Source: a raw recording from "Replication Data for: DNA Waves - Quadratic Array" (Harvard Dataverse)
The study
The authors push solutions of purified, fluorescently stained DNA by pressure through a microfluidic channel holding a square array of fixed micropillars and film the DNA. DNA length, concentration, buffer and pressure vary between recordings. There are no cells or enzymes, and single molecules are not resolved.

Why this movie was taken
It is one of a series with phage lambda DNA (48.5 kbp), 400 ng/uL in 5x TE with beta-mercaptoethanol (inferred 3%), at different pressures; here nominally 2000 mbar. Single widefield fluorescence view, 10x, mid-array (inferred from file name). Grey is DNA-bound dye (YOYO-1 per the paper); brightness roughly follows local DNA amount and illumination. The dark lattice is pillars, pitch about 18 µm; walls are also dark. About 1.60 µm per pixel (inferred). 225 consecutive raw frames, 21.0 ms apart, exposure 19 ms, 16.42 to 21.13 s into a 60 s recording. Pressure switching times and flow direction along the channel are not recorded; fluid may pass several pillars between frames, so frame-to-frame tracking can mislead. Contrast is fixed for this movie (gamma 0.8) and not comparable with others.

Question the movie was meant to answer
How is DNA fluorescence distributed across the pillar array at this pressure, and does the distribution change over time?

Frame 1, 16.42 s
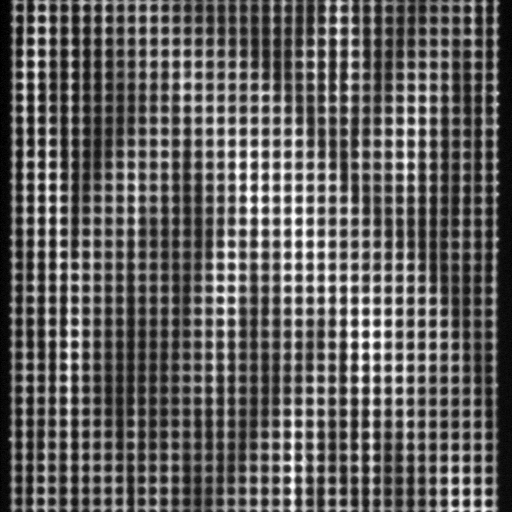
The system is a crowded solution of phage lambda DNA forced through a forest of fixed pillars. Each molecule is a flexible coil, about a micrometre across at rest and roughly 16 µm long when fully extended (somewhat longer with bound dye), close to the pillar pitch. At 400 ng/µL, about four times the overlap concentration reported for this solution [PMC10893274], neighbouring coils interpenetrate, so the solution should be viscoelastic. Flow through the gaps shears and stretches DNA, and entropic elasticity pulls it back. If the flow deforms coils faster than they relax, elastic stress can build up from pillar to pillar and disturb the flow. The movie probes whether DNA stays uniform at 2000 mbar, and whether any pattern lasts.

In this frame, DNA is already unevenly distributed. DNA-rich zones many pillars wide run obliquely, including two that diverge from mid-array, alternating with poorer streaks along the channel. In rich zones DNA fills both the lanes and the gaps between successive pillars; in poor zones those gaps dim most while the lanes keep some. DNA-poor stagnant pockets of this kind are known from the gaps between successive pillars in square arrays [PMC10893274]. Such sharp local contrast argues against uneven illumination alone. An elastic flow instability is my leading guess, but incomplete mixing remains possible, and one frame cannot show movement.

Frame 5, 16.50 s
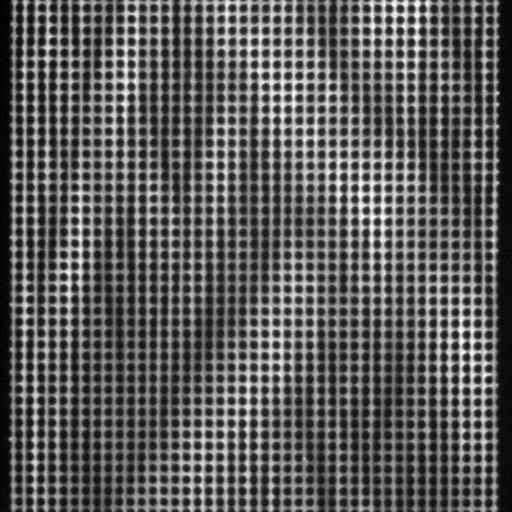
The DNA-rich zones are travelling along the channel while largely keeping their form, so the uneven distribution is a moving pattern, not one fixed to the pillars or the illumination. Over 84 ms, several separate zones, including the brightest knot on one arm of the diverging pair, shift roughly 10 to 14 pillars toward the same end, about 2 to 3 mm/s. Each step is only a few pillars, small against the zones themselves, which makes the tracking plausible.

The pattern also reshapes: an initially narrow streak follows into view and broadens into an oblique band crossing many lanes, while poorer solution trails the brightest knot. Where poor zones arrive, the gaps between successive pillars dim, although the pillars are unchanged.

The DNA may simply be carried with the fluid, or the zones may be waves through which molecules pass; without flow direction or speed, I cannot separate these. The reshaping fits an elastic instability but does not exclude unmixed DNA being advected.

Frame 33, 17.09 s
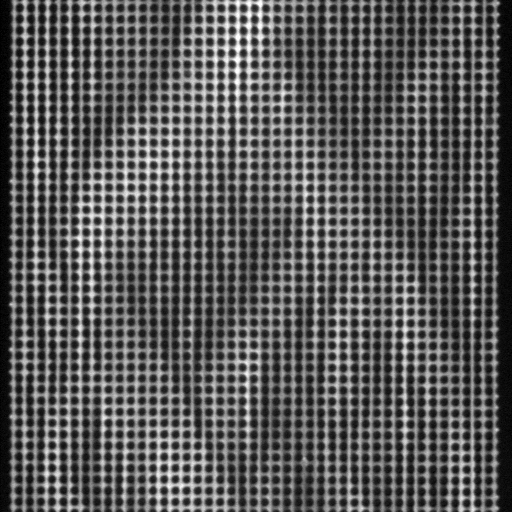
The DNA solution keeps producing new rich and poor zones, so the unevenness is sustained, while no individual zone lasts in place. About 45 pillar rows (0.8 mm) are in view, so at the earlier 2 to 3 mm/s their contents would be replaced once or twice in this 0.59 s. I therefore do not match zones between the two frames.

An especially DNA-rich oblique band appears near 16.7 s. By 16.9 s another strong band tilts the opposite way, and at 17.09 s two arms again diverge across mid-array. Both tilts therefore recur, as the mirror symmetry of a square array would allow. The same pillar gaps fill and dim repeatedly, which argues against lasting DNA trapping or clogging there.

This recurrence strengthens the case for an elastic instability, in which stretched coils probably feed stress back into the flow and redistribute DNA. A continuing supply of unmixed DNA is less likely but still possible; neither stretching nor stress is visible here.

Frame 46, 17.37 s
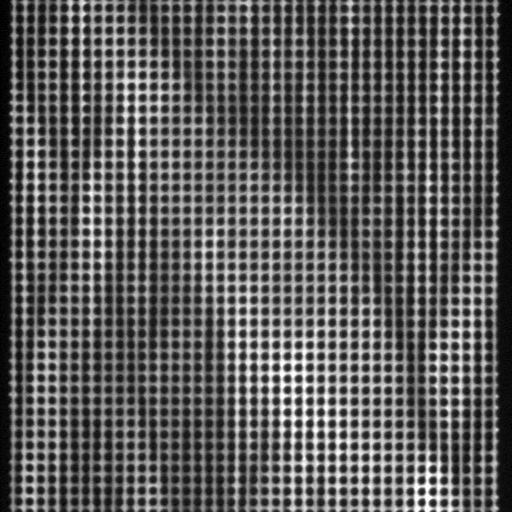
The DNA solution has traded its two diverging arms for one dominant oblique band, about 13 to 16 lanes wide and running much of the length in view, with only a shorter opposite-tilted zone near one wall. The mirror symmetry is therefore broken for now. Several knots still travel toward the same end at roughly 3 mm/s; the one between the former arms covers about 21 pillars in 0.13 s. Most DNA seen at 17.09 s has probably left, so the band is largely a newer stretch of pattern. Carrying an oblique band along the channel also makes it sweep across the lanes, without requiring sideways DNA transport.

The band's leading side is sharp, bordered by a narrow DNA-poor strip, while its rear breaks into streaks. Such steep, asymmetric fronts suit a nonlinear elastic wave better than passively drifting, poorly mixed DNA, though they do not prove it. Bridges between pillars inside the band look slightly slanted, perhaps from cross-lane flow.

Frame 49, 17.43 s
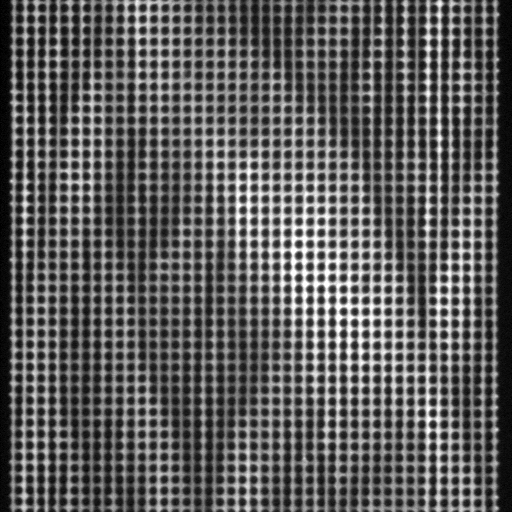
The DNA pattern is being carried along the channel at different speeds in different lanes, so the oblique band is distorted rather than moved as a rigid sheet. Over 63 ms, the band's middle advances about 10 pillars (near 3 mm/s), while a knot nearer the adjacent wall advances only about 6 (1.7 mm/s) and thins into a narrow streak along one or two lanes. Lanes beside the other wall are similarly slow. This refines my single earlier speed.

Knots stay close to their own lanes, supporting the idea that the band's sideways sweep needs little cross-lane DNA transport. Slower flow near both walls probably contributes to the spread, although uneven resistance where DNA is concentrated could add to it; pattern speed still need not equal fluid speed.

The sharp front and its DNA-poor strip persist, and poor solution follows the rear, so the contrast survives this shearing. The slanted bridges move with the band and lean against its tilt, which makes local cross-lane flow more plausible than a fixed pillar effect.

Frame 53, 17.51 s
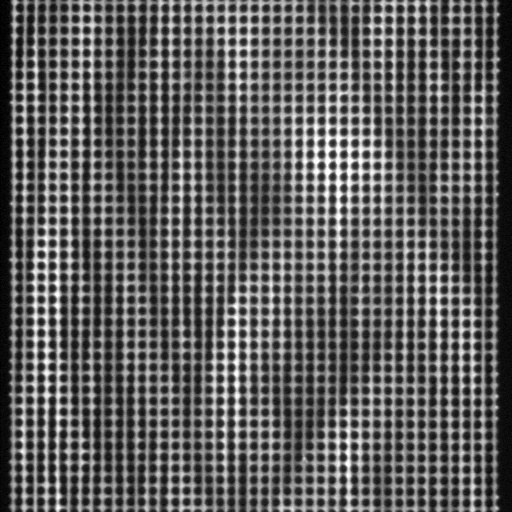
The DNA solution is breaking its long oblique band into shorter rich zones while new ones arrive behind it. Over 84 ms the band's dense middle shrinks to a compact, round-fronted knot about eight lanes wide, whose peak advances roughly 9 pillars (near 1.9 mm/s) and trails a streak one or two lanes wide. The knot nearer the adjacent wall advances about 11 and spreads into a weaker zone, so it is no longer slower than the middle. Unequal lane speeds alone therefore do not explain the break-up; the band's rear part loses DNA signal as it travels.

The poor strip ahead has faded on its wallward side, so the sharp front I described survives only in part. Poorer solution follows the knot, and an initially faint rich zone strengthens behind it, its edge tilted the opposite way; symmetry is partly returning.

If fluid moves near the pattern's usual 2.5 mm/s, DNA passes a pillar every 7 ms or so, far below the 1.43 s relaxation time measured for lambda DNA in closely related work [PMC10893274]. Coils would then stay stretched between pillars, favouring elastic instability, though fluid speed remains unmeasured.

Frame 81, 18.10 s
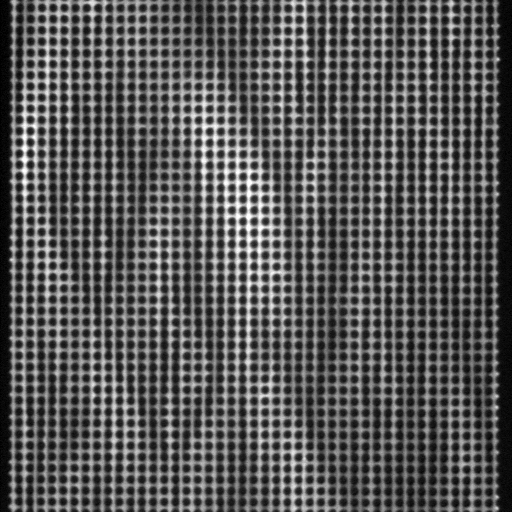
The DNA solution is still regenerating its pattern rather than settling, and the balance between the two tilts keeps switching. At the earlier speeds, DNA-rich zones would cross the view about 1.5 to 2.5 times in 0.59 s, so the compact knot has gone and the present band is new. Two arms meet across mid-array near 17.7 s, and by 17.8 s one has become a narrow, very DNA-rich ridge. A broad zone with the opposite tilt dominates at 17.9 s, two arms meet again at 18.0 s, and now one oblique band prevails. The return of symmetry was therefore brief.

Bridges between pillars lean one way in rich zones of one tilt and the other way in the opposite tilt, each time against the slope of the band, most clearly at 17.9 s; in poor zones they hardly lean at all. This supports real cross-lane flow inside the bands, in line with the left-right switching of flow and DNA orientation seen at high magnification in square arrays [PMC10893274]. Such repeated switching fits a fluctuating elastic instability better than leftover unmixed DNA.

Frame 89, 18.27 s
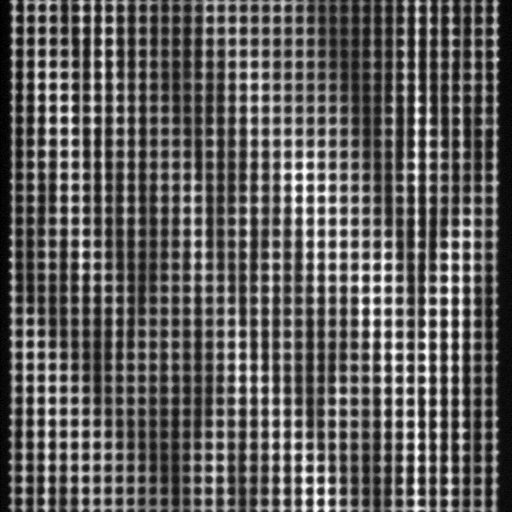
The DNA solution is extending its oblique band toward one wall, and this time the pattern can be followed. The rich zone at the band's rear at 18.10 s has advanced about 26 pillars (about 2.8 mm/s) to become the first knot of the present, broader band, while its continuation reaches the lanes near the wall. The band as a whole is therefore longer than the view, and its shift across the array is mostly an oblique structure moving along the channel; individual knots drift only a lane or two.

Along the way, the DNA pattern is remodelled. The leading knot fades within about 60 ms, two arms diverge briefly near 18.17 s, and the rear then strengthens until it meets an opposite-tilted zone beside the wall. Passive carriage alone explains such strengthening poorly, so DNA is probably being redistributed by fluctuating elastic flow, although hidden depth motion could contribute. A broad DNA-poor wedge still precedes the band, keeping its leading edge distinct.

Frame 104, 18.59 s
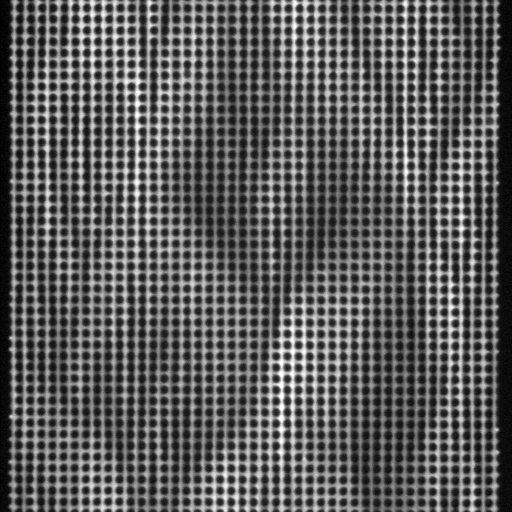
The DNA solution is now organising its rich zones into successive fronts with two arms each, rather than just one oblique band. Soon after 18.27 s an opposite arm joins the band at mid-array, and this leading apex, briefly very DNA-rich, leaves by about 18.4 s. A second point-first front follows and stays recognisable until about 18.52 s. By 18.59 s its arms have been joined from behind by fainter ones of the opposite tilts, which meet at a compact knot and close a DNA-poor, diamond-shaped patch; one stronger arm trails the knot. The knot covers about 10 pillars in 63 ms (about 2.8 mm/s), as before.

The fronts are irregularly spaced, roughly 25 to 40 pillar rows apart, with DNA-poor patches between their arms. Near-symmetry therefore returned for longer than my "brief" suggested. Arms that meet both ahead of and behind the same poor patch suggest paired waves of opposite tilt overlapping, probably coupled through elastic stress. Faster mid-array flow could also bend fronts into chevrons, but would not explain arms that join at the rear.

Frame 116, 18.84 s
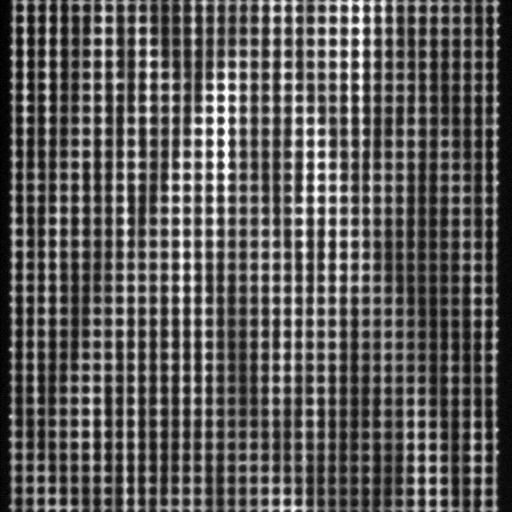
The DNA solution now carries oblique bands of both tilts that cross one another, so rich zones form an X and later again enclose a poorer, diamond-shaped patch. The bands first cross fully near 18.63 s, one tilt dominates around 18.67 s, and by 18.75 s both are strong again. Most of the DNA pattern seen at 18.59 s has since left.

A weak mid-array streak gains DNA from about 18.71 s and becomes a dense, round-fronted knot. It keeps to nearly the same lanes while advancing about 12 pillars in 84 ms (about 2.6 mm/s), and a second knot now runs a few rows behind it, several lanes away.

Crossing bands suit two interacting families of elastic waves, and weaken the idea that faster mid-array flow merely bends fronts. In related square arrays with circular pillars, two mirror-image wave orientations occur with equal probability [PMC10603618]. DNA probably gathers where the families meet, though stress and fluid speed remain unmeasured.

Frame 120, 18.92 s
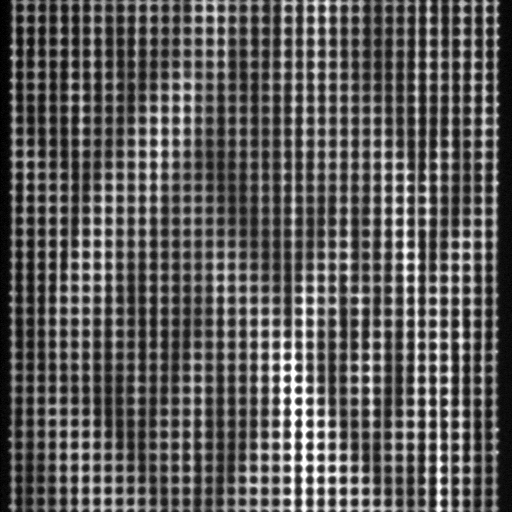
The DNA solution renews its crossing pattern as one generation of rich zones leaves and another enters. The dense knot described at 18.84 s runs out of view by about 18.90 s, while its companion spreads and fades. The trailing part of their band advances about 12 to 13 pillars (near 2.7 mm/s) and loses contrast.

A very DNA-rich knot enters mid-array at 18.86 s and keeps to nearly the same lanes, advancing about 6 pillars in the last 42 ms (near 2.7 mm/s). Weaker oblique arms now extend ahead of and behind it, roughly an X. This supports DNA gathering where the two wave families meet, though the knot entered already rich, so its formation was not seen.

Several lanes in from one wall, another zone's front moves 18 to 20 pillars in 84 ms, apparently 4 mm/s, while its dense body advances at only about 2.5 mm/s and the lanes right beside the wall at about 1.7 mm/s. The extra speed of the front is therefore probably DNA enrichment at its tip, a change of pattern more than transport, and near-wall lanes still appear slower.

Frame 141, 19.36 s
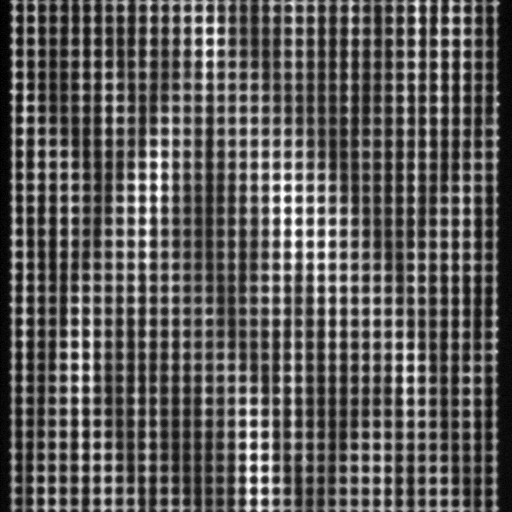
The DNA pattern passes through a weaker phase and then rebuilds, so this flow is intermittent rather than steadily wavy. The mid-array knot stretches into an oblique band by 18.99 s. By 19.07 s rich and poor zones differ less, though DNA never becomes uniform. A new band then enters and by 19.22 to 19.28 s spans most of the view, its leading knot advancing about 8 to 9 pillars in 63 ms (near 2.5 mm/s) in nearly the same lanes.

By 19.36 s that knot probably forms the leading apex of two diverging arms, enclosing a DNA-poor patch. Farther back, one arm has strengthened into a rich zone about six lanes wide, away from any obvious crossing. DNA therefore does not gather only where wave families meet, as I had suggested; uneven flow along a single band may also concentrate it. Another dense knot follows mid-array. Weakening and renewal fit fluctuating elastic stress, but variable DNA supply from upstream could contribute.

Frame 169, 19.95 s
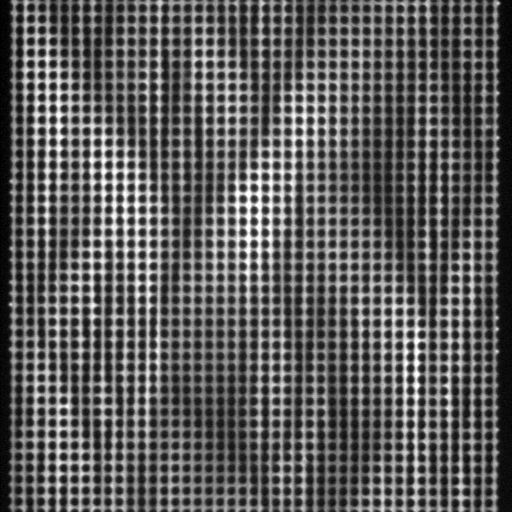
The DNA solution keeps replacing its pattern, and its V-shaped fronts have changed orientation: the point led at 19.36 s, whereas rich arms now open toward the leading end and join behind. Several generations have probably passed in 0.59 s. The old arms run forward, the opposite V is clear by 19.55 to 19.66 s, broad contrast weakens near 19.76 s, and one dense oblique band takes over by 19.85 s. Its middle advances about 16 pillars in the last 0.1 s (near 2.8 mm/s) to become one arm of the present V. Because both orientations recur at similar speed, a fixed fast-centre flow profile cannot set the shape; shifting overlap of the two wave families probably does.

During the weak phase, DNA still outlines lanes more strongly than gaps, yet a moderately bright patch now has its gaps filled about as fully as a typical rich zone. Gap filling therefore does not simply follow total DNA. Local cross-lane flow may sweep DNA into the DNA-poor pockets between successive pillars, and the bridges in that patch lean accordingly, though hidden depth motion could also contribute.

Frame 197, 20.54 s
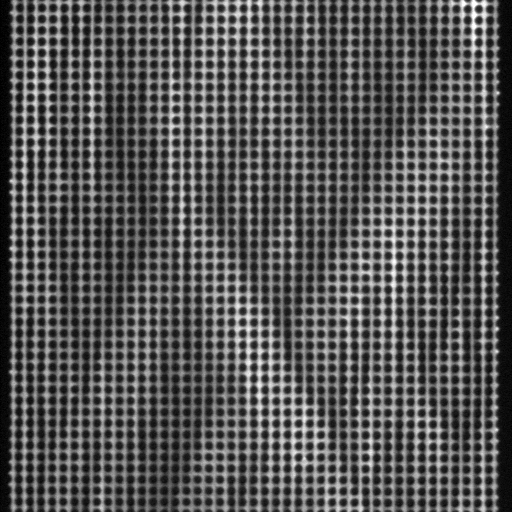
The DNA solution alternates between opposite-tilt bands meeting ahead and behind, so V reversal is recurrent. One oblique band dominates until about 20.25 s, its dense middle advancing about 16 pillars in 0.1 s (near 2.7 mm/s). By 20.35 to 20.44 s an opposite arm gives a point-first chevron, and at 20.54 s two arms again join behind, around a DNA-poor wedge.

Beside one wall, the band's later portion gains DNA as it travels, filling gaps across several lanes by 20.44 s before mostly leaving. An opposite-tilted arm follows near that wall. Perhaps the wall blocks cross-lane flow and reflects the wave, linking the two families, but one sequence cannot establish this.

A mid-array knot seen at 20.35 s fades before transport at this speed should remove it, while a chevron arm probably thins into the present narrow streak. Such gains and losses still favour active redistribution by fluctuating elastic flow over passive carriage, with hidden depth motion unresolved.

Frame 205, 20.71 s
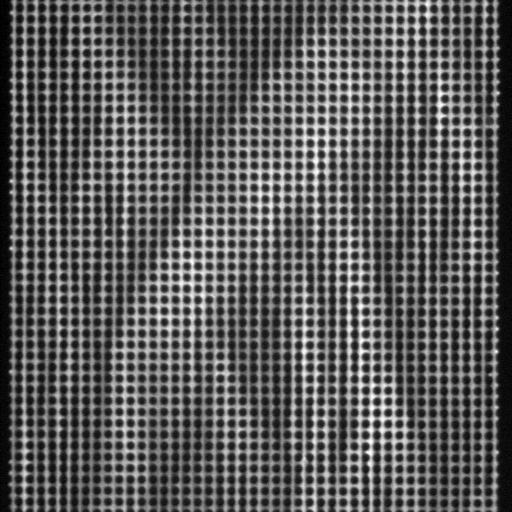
The DNA solution drops one arm of its V and quickly rebuilds a zigzag. The arm that crossed mid-array at 20.54 s is still clear at 20.56 s but almost gone by 20.60 s, although carriage at the usual speed would leave most of it in view. Fluctuating flow has probably redistributed its DNA, although hidden depth motion could mimic this.

Meanwhile, a dense knot enters at the rear of the surviving band and advances about 14 pillars in 0.1 s (near 2.4 mm/s), in nearly the same lanes. As it travels, its peak weakens and gap filling extends along the band, which becomes more continuous.

By 20.71 s, opposite-tilted arms flank the band: one meets it behind a DNA-poor wedge, the other encloses poorer solution at its rear. Both V orientations therefore coexist, so the V "reversal" I described may partly be successive parts of one crossing-wave lattice passing through view rather than switching in time.

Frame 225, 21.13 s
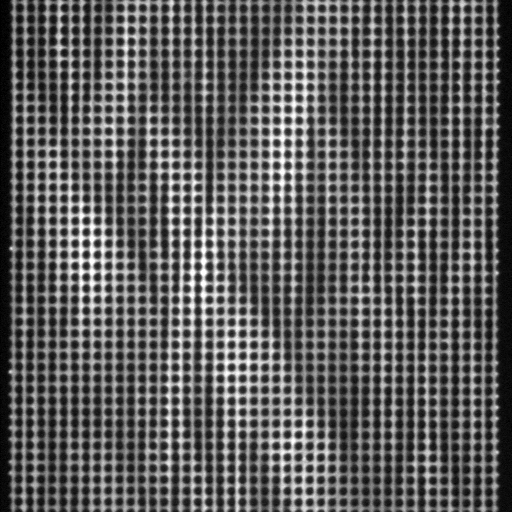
The DNA solution is still rebuilding its zigzag as the recording ends. The earlier band bends into an opposite-tilted one by 20.77 s, enclosing a DNA-poor diamond. At the bends, DNA becomes confined to narrow streaks; one keeps to nearly the same one or two lanes while advancing about 24 pillars in 0.15 s (near 3 mm/s). This partly restores my idea that DNA gathers where the two wave families meet.

The opposite-tilted band then dominates at 20.92 to 20.98 s, with a sharp leading edge and an arm joining it from behind a DNA-poor wedge. By 21.07 s, successive Vs lie across the array, and at 21.13 s several dense knots and a new oblique band have replaced them.

Over 4.7 s, the DNA never becomes uniform and no zone stays fixed. Fluctuating, interacting elastic waves remain the best explanation, but without measured stress, fluid speed or upstream DNA supply they are not proven.

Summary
Concentrated lambda DNA, about four times its overlap concentration [PMC10893274], behaves as an overlapping, probably viscoelastic solution: pillar gaps deform the coils, entropic elasticity restores them, and stress may persist across many pillars because the reported relaxation time, 1.43 s [PMC10893274], far exceeds the roughly 7 ms per pillar implied by the pattern speed. Throughout the movie the DNA forms moving rich and poor zones. Two arms diverge from mid-array at 16.42 s; one broad oblique band dominates by 17.37-17.43 s and breaks up by 17.51 s. Successive two-armed fronts follow, closing a DNA-poor diamond by 18.59 s, with bands crossing from 18.63 s. Contrast weakens near 19.07 s, then strong bands and knots return by 19.36 s. Later, Vs of both orientations recur, coexisting at 20.71 s, and new knots and bands are still forming at 21.13 s. The pattern as a whole travels toward one end at about 2.5 mm/s, nearer 3 mm/s in some mid-array knots and about 1.7 mm/s near the walls, mainly within its lanes, while zones gain or lose DNA signal. Fluctuating, interacting elastic waves are my best explanation, but neither stress, stretching nor fluid speed was measured.

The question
DNA fluorescence is uneven at this pressure. Oblique bands, knots and streaks, from one lane to many pillars wide, alternate with DNA-poor wedges. Rich zones usually fill both lanes and gaps, whereas poor zones mostly lose DNA signal from the gaps, which vary about twice as much as the lanes. The distribution changes continually: a fixed spot loses memory of its brightness within about 0.06 s, without a regular return, and the two mirror-image tilts are about equally strong overall while trading dominance. Unevenness persists without a clear trend toward uniformity, despite weaker phases near 19.07 and 19.76 s. Companion recordings of the same solution help with the cause: at 25 and 200 mbar the DNA shows only nearly steady lengthwise stripes, with hardly any change over time, whereas at 750 mbar oblique zones already travel at about 0.8 mm/s toward the same end of the view. Uneven supply therefore exists, but at low pressure it appears as lengthwise stripes, which favours a flow instability for the oblique pattern. The movie answers the descriptive question clearly for these 4.7 s; it cannot itself show onset or the full 60 s, and one excerpt per pressure does not fix a threshold.

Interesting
1. Zones gain or lose DNA signal as they travel (18.71-18.84 and 20.56-20.60 s). Flow may redistribute DNA through stress-concentration coupling, or DNA may move in depth. Confidence: high for the signal changes, moderate for redistribution. Test with fast confocal imaging, tracer beads and an inert co-dissolved dye; upstream imaging would check supply.

2. Gap filling only partly follows total DNA (19.76 s), and bridges between pillars lean against the tilt of their band, reversing with it, while in poor zones they hardly lean (17.43, 17.89 s). Cross-lane flow probably sweeps DNA into pockets that otherwise stay depleted; left-right switching of DNA orientation is known in square arrays [PMC10893274]. Confidence: high for the lean, moderate for the cause. Test with high-magnification bead velocimetry and polarised imaging of the DNA.

3. Opposite tilts cross and form Vs of both orientations (18.63, 18.84, 20.71 s). They are probably the two mirror-image wave families known for circular pillars, of which triangular pillars select one [PMC10603618] and which disordered arrays suppress at large scale [PMC10893274]. Wall reflection may link them. Confidence: high for the geometry, moderate to high for two families, low for reflection. Test with wider channels, rotated arrays, and shorter DNA to shorten relaxation.

